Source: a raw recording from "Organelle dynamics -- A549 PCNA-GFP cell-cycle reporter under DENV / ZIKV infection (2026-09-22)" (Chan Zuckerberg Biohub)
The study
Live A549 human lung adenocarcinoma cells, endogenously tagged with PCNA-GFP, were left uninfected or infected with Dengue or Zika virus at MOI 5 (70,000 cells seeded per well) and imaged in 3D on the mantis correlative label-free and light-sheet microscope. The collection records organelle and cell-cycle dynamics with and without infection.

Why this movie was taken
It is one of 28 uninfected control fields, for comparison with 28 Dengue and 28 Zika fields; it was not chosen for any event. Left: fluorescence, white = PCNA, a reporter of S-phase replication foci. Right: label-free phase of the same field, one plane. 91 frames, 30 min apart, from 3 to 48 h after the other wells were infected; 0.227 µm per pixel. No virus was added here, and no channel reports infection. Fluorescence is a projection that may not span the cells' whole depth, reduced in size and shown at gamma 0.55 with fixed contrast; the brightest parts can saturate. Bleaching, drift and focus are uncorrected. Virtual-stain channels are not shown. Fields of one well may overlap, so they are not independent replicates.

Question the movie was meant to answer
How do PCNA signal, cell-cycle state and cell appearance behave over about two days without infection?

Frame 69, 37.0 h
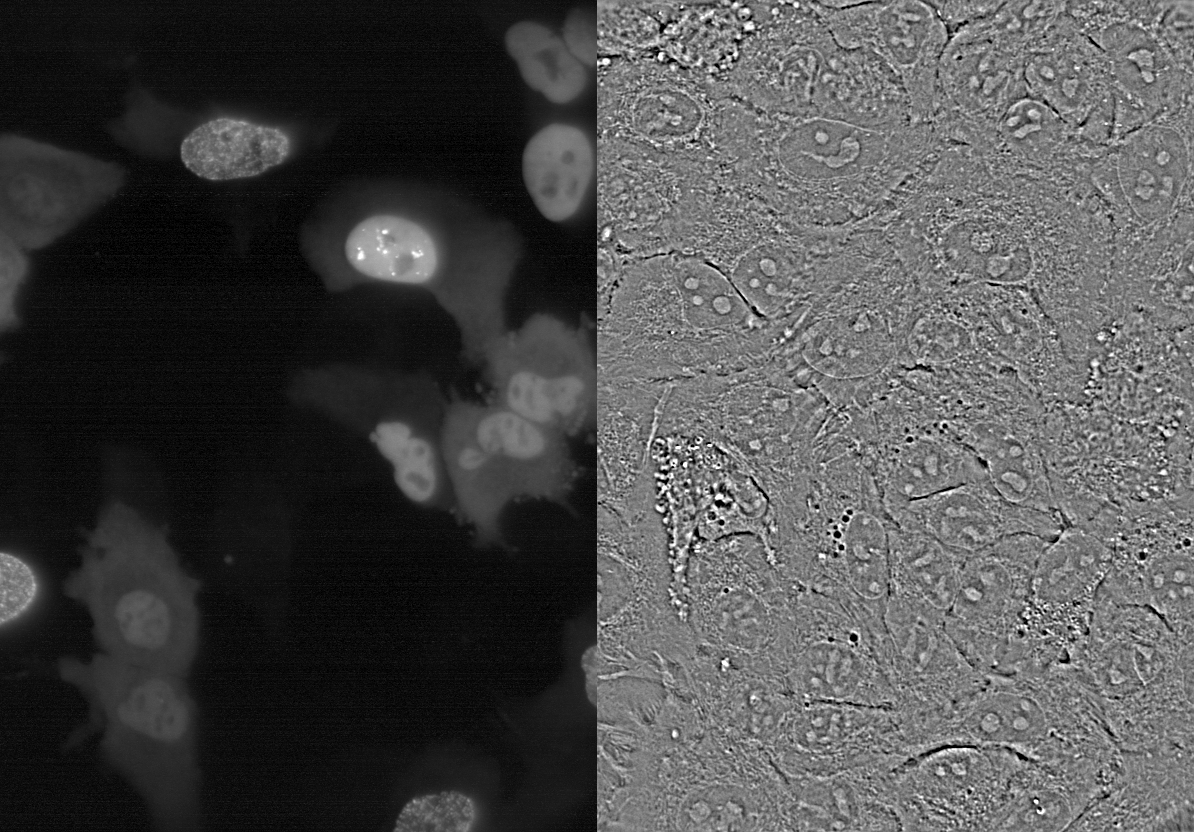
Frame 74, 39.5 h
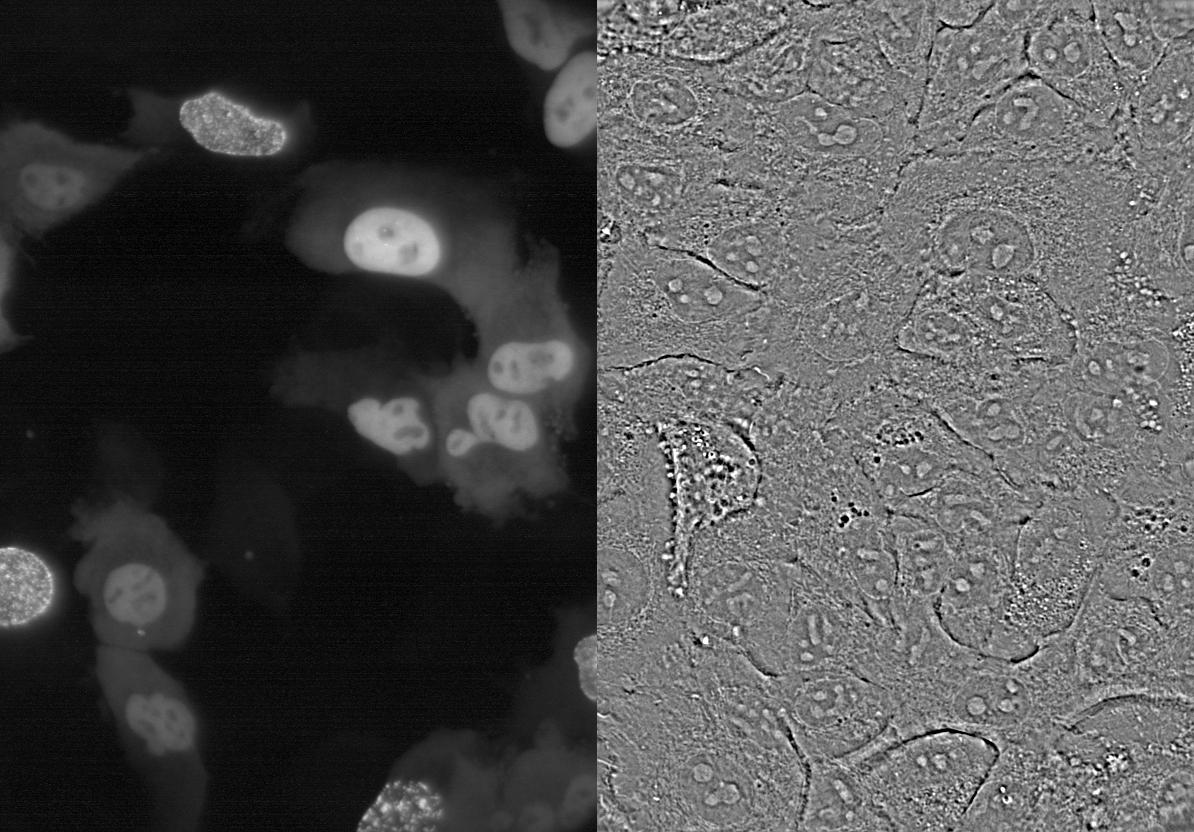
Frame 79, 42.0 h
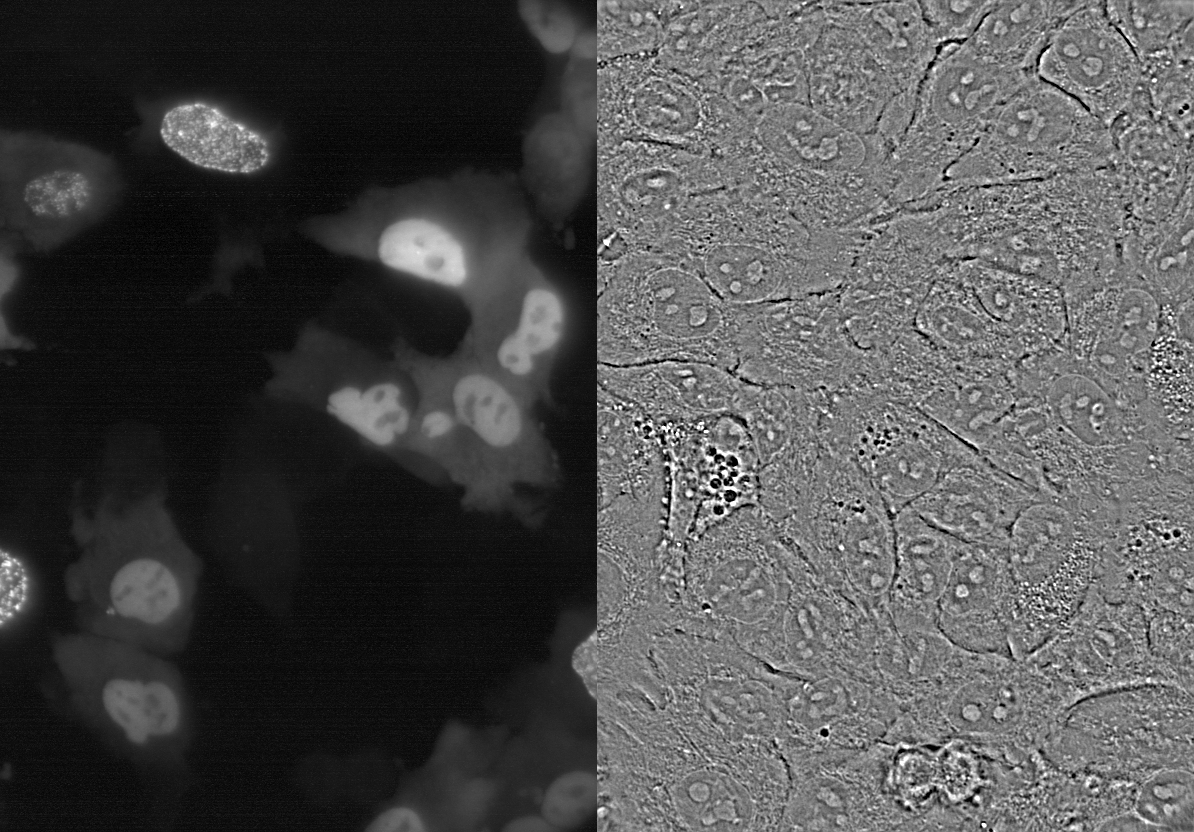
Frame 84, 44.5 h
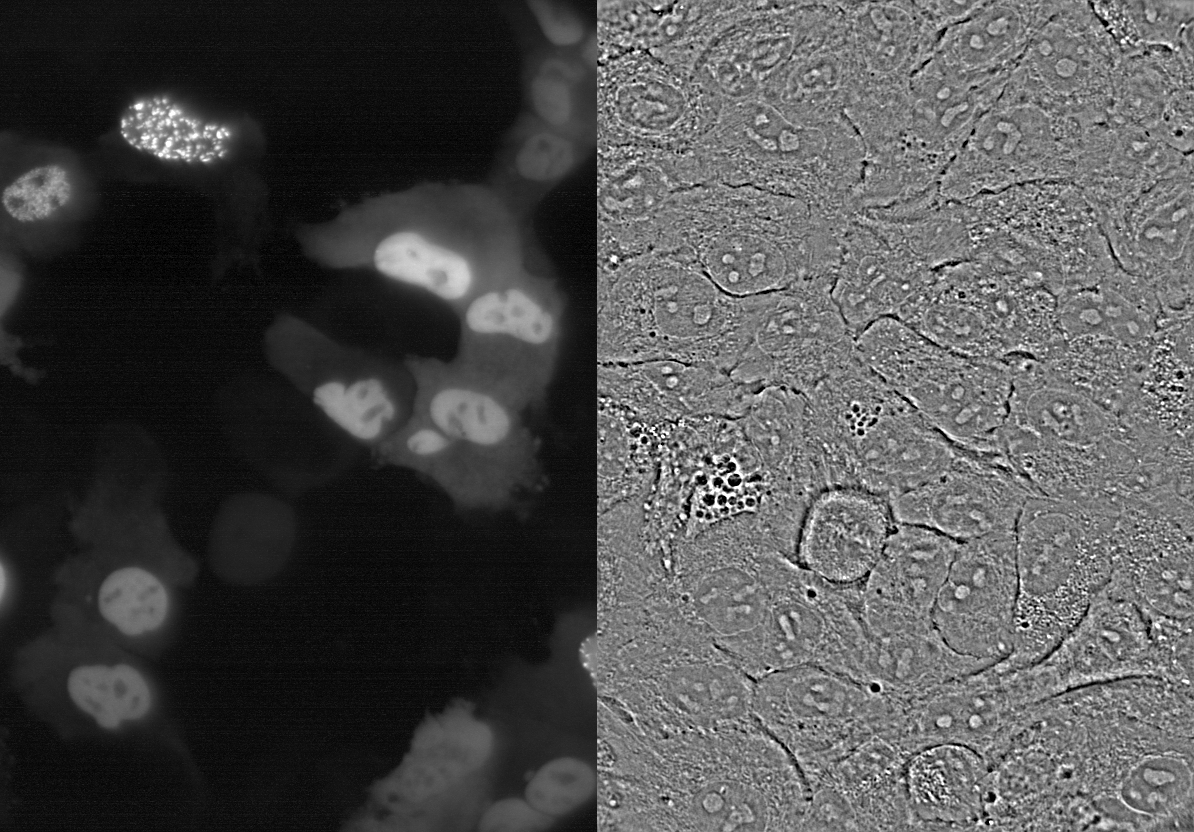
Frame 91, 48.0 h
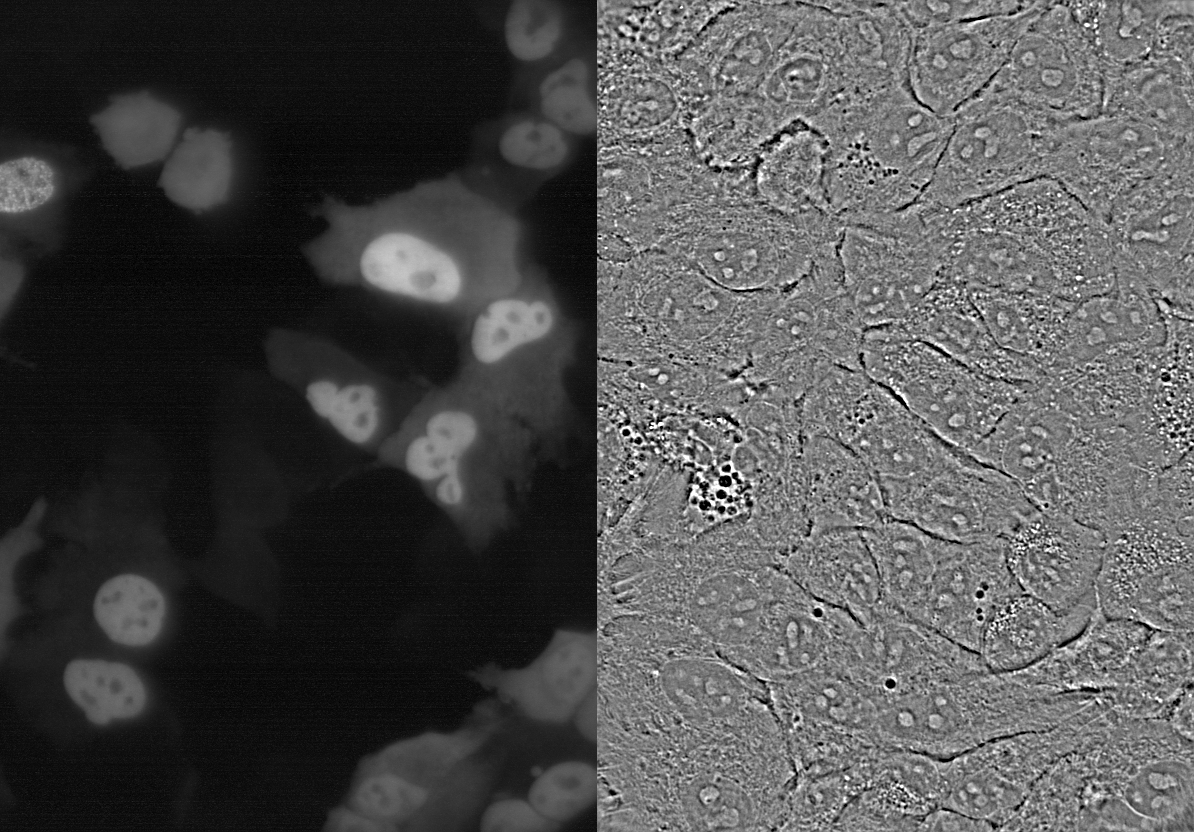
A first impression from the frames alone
Apparent G2 stall of at least 10.5 h, with tiny PCNA spots that may persist after S phase. Seen: this cell goes through S phase (24.0-37.5 h) and becomes smooth, but does not divide by 48 h. Five other followed cells round 1.5-4 h after losing their foci. In the close-ups its nucleus is not perfectly smooth: a few pinpoint spots seem to remain around 37.5-42.5 h. The nucleus stays among the brightest and bends from an oval to an elongated shape. Established: PCNA can stay loaded at unfinished replication or repair sites, and p53-competent cells can also leave G2 for a G1-like tetraploid state. Inference: a few unresolved late-replicating sites may hold the cell in G2. This would be a candidate spontaneous, unperturbed example with its full preceding S phase on record.

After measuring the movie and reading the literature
Uninfected cell stalls between DNA copying and division
In an uninfected culture, one lung cancer cell copied its DNA but then did not divide for at least 10.5 hours, while 27 other cells that divided took 1 to 7 hours, and a tiny speck of replication protein was seen on and off at one place in its nucleus for about the first 4.5 to 6 of those hours.

The causal idea is untested, and the evidence available is partly against it. No marker shows DNA content, checkpoint activity or damage. The spots disappear before the stall ends, and a second non-dividing cell has no spot above threshold.

What is seen is firmer. One cell shows foci from 24.0 to 37.0 h, is smooth from 37.5 h and does not round by 48.0 h, so the delay is at least 10.5 h. Of 29 S-phase exits scored in five uninfected fields of one well, 27 divided after a median of 2.0 h (range 1-7 h) and two did not divide. This is a selected set, not a rate for A549.

The spots are above a measured null: 0.6% of 168 G1 nucleus-frames exceed the threshold, against 6 of 22 frames in this cell after S phase. After registration a peak recurs at one nuclear site in 11 of 12 frames from 38.0 to 43.5 h, but four of those are about as weak as G1 noise. I did not run a random-position null. Most dividers (20 of 27) also keep a spot briefly, usually only in the first smooth frame. This cell keeps one longest, followed by the slowest divider, in field 0020.

Among dividers, later last spots go with longer G2 (rho 0.54, p=0.004), but longer G2 gives more time to see spots. Comparing only at 0.5 h after S exit gives 3.0 h with a spot (9 cells) and 2.0 h without (18), p about 0.07 by hand from a check, and the slowest divider falls in the spotless group.

The two non-dividers differ. The field 0010 cell loses about half its mean nuclear PCNA, as expected for leaving the cycle, although bleaching is uncorrected. The main cell's mean rises about 30%, but only about 14-15% once area is included, and dividers also rise. I therefore favour a long G2-like delay over completed exit, without excluding exit.

Projection cannot create the absence of mitosis. It could place a granule lying above or below over the nucleus, or hide a site that left the imaged depth when the nucleus bent at about 41-46 h, so neither the spot's nuclear location nor its disappearance is certain. Gamma and 8-bit scaling affect z values; no pixels saturate from frame 70 on.

The nearest paper opened, PMC11876327, already describes p21-dependent G2 arrest in A549 with a PCNA reporter, after drugs. What remains is one untreated cell with its S phase, residual spot and stall on record. The useful next step is to test early spots against G2 length across the archive's other control fields.

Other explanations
(1) Long tail of G2, dividing after 48 h: about 35% (part of the 73%). For: one of 27 dividers took 7 h; censored. Against: 10.5 h exceeds all 27.
(2) Checkpoint or early p53/p21-type arrest: about 38% (the rest of the 73%). No marker tests it.
(3) Exit from G2 to a tetraploid quiescent or G1-like state already under way: about 25%. For: known in p53-competent cells. Against: exit lowers nuclear PCNA; here it does not fall. The field 0010 cell falls to 0.51 of its start over 28 frames and fits exit better, though bleaching is uncorrected.
(4) Tracking swap or missed mitosis: about 2%. Continuous track, no rounded frame or daughters.
On the spots: (5) leftovers of normal S-phase completion, unrelated to the stall: about 60%. 20 of 27 dividers have a spot after the first smooth frame begins, but median last spot is that first frame. (6) Stable PCNA body, repair site, or a fluorescent granule above or below the nucleus: about 15%; a projection cannot separate these. (7) Noise: under 5% for the frames above threshold.
(8) Light dose: not testable. Neighbour compression as the first cause: disfavoured, because bending begins about 41 h, after 3.5 h of delay.

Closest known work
NEAREST, opened: PMC11876327: A549 with mRuby-PCNA and a CDK2 sensor. Same: cell line, PCNA-based phases, p21-dependent quiescence; G2 arrest after chemotherapy and in 1 of 20 control-siRNA cells given aphidicolin; single-cell phase lengths plotted (caption Fig 4d, figure not seen, may already contain long G2 cells in untreated A549). Differs: the passages read do not follow residual PCNA spots. Left as new: at most this one untreated cell's history of S phase, recurrent spot and stall.
PMC5364389 (passages): RPE1 mRuby-PCNA; p53/p21-dependent G2 arrest after aphidicolin or Nutlin-3; natural S-phase damage raises p21 in mother G2. Differs: drug-induced G2 arrest.
PMC9226383 (passages): mild replication stress gives DNA synthesis throughout G2 and an ATR block to mitosis; barely detected in DMSO controls. Same idea; differs: drug and EdU-based.
PMC12316910 (passages): G2-to-G1 collapse after DNA damage in RPE1; kin to the field 0010 cell.
PMC5464964 (passages): endogenous mRuby-PCNA; its loss marks exit to quiescence.
Abstract only: PMC6039720, replication restrains mitotic kinases; PMC4956615, PCNA retained into G2/M in elg1-deleted yeast.

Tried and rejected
A check counted a neighbouring S-phase nucleus as spots (z 11-23) in the field 0010 non-divider. A tighter mask and larger erosion in a check removed them (z at most about 5), so a check values for that cell are discarded; the tighter mask is blind near the nuclear edge, and the G1 null was not rerun with it. That cell's spot score covers its first 30 frames; later automatic stitching failed (mask too small, lost after frame 64), so its identity to frame 91 rests on viewing. One field 0010 divider (exit frame 16) had only 3 of its 8 G2 frames scored for spots. Integrated PCNA in a check is erratic (1.26 to 0.65) where masks shrank; not used. Three dividers also show mean PCNA rising 7-10% by their last sampled frame, so a rise alone does not mark arrest. Dengue calls rejected.

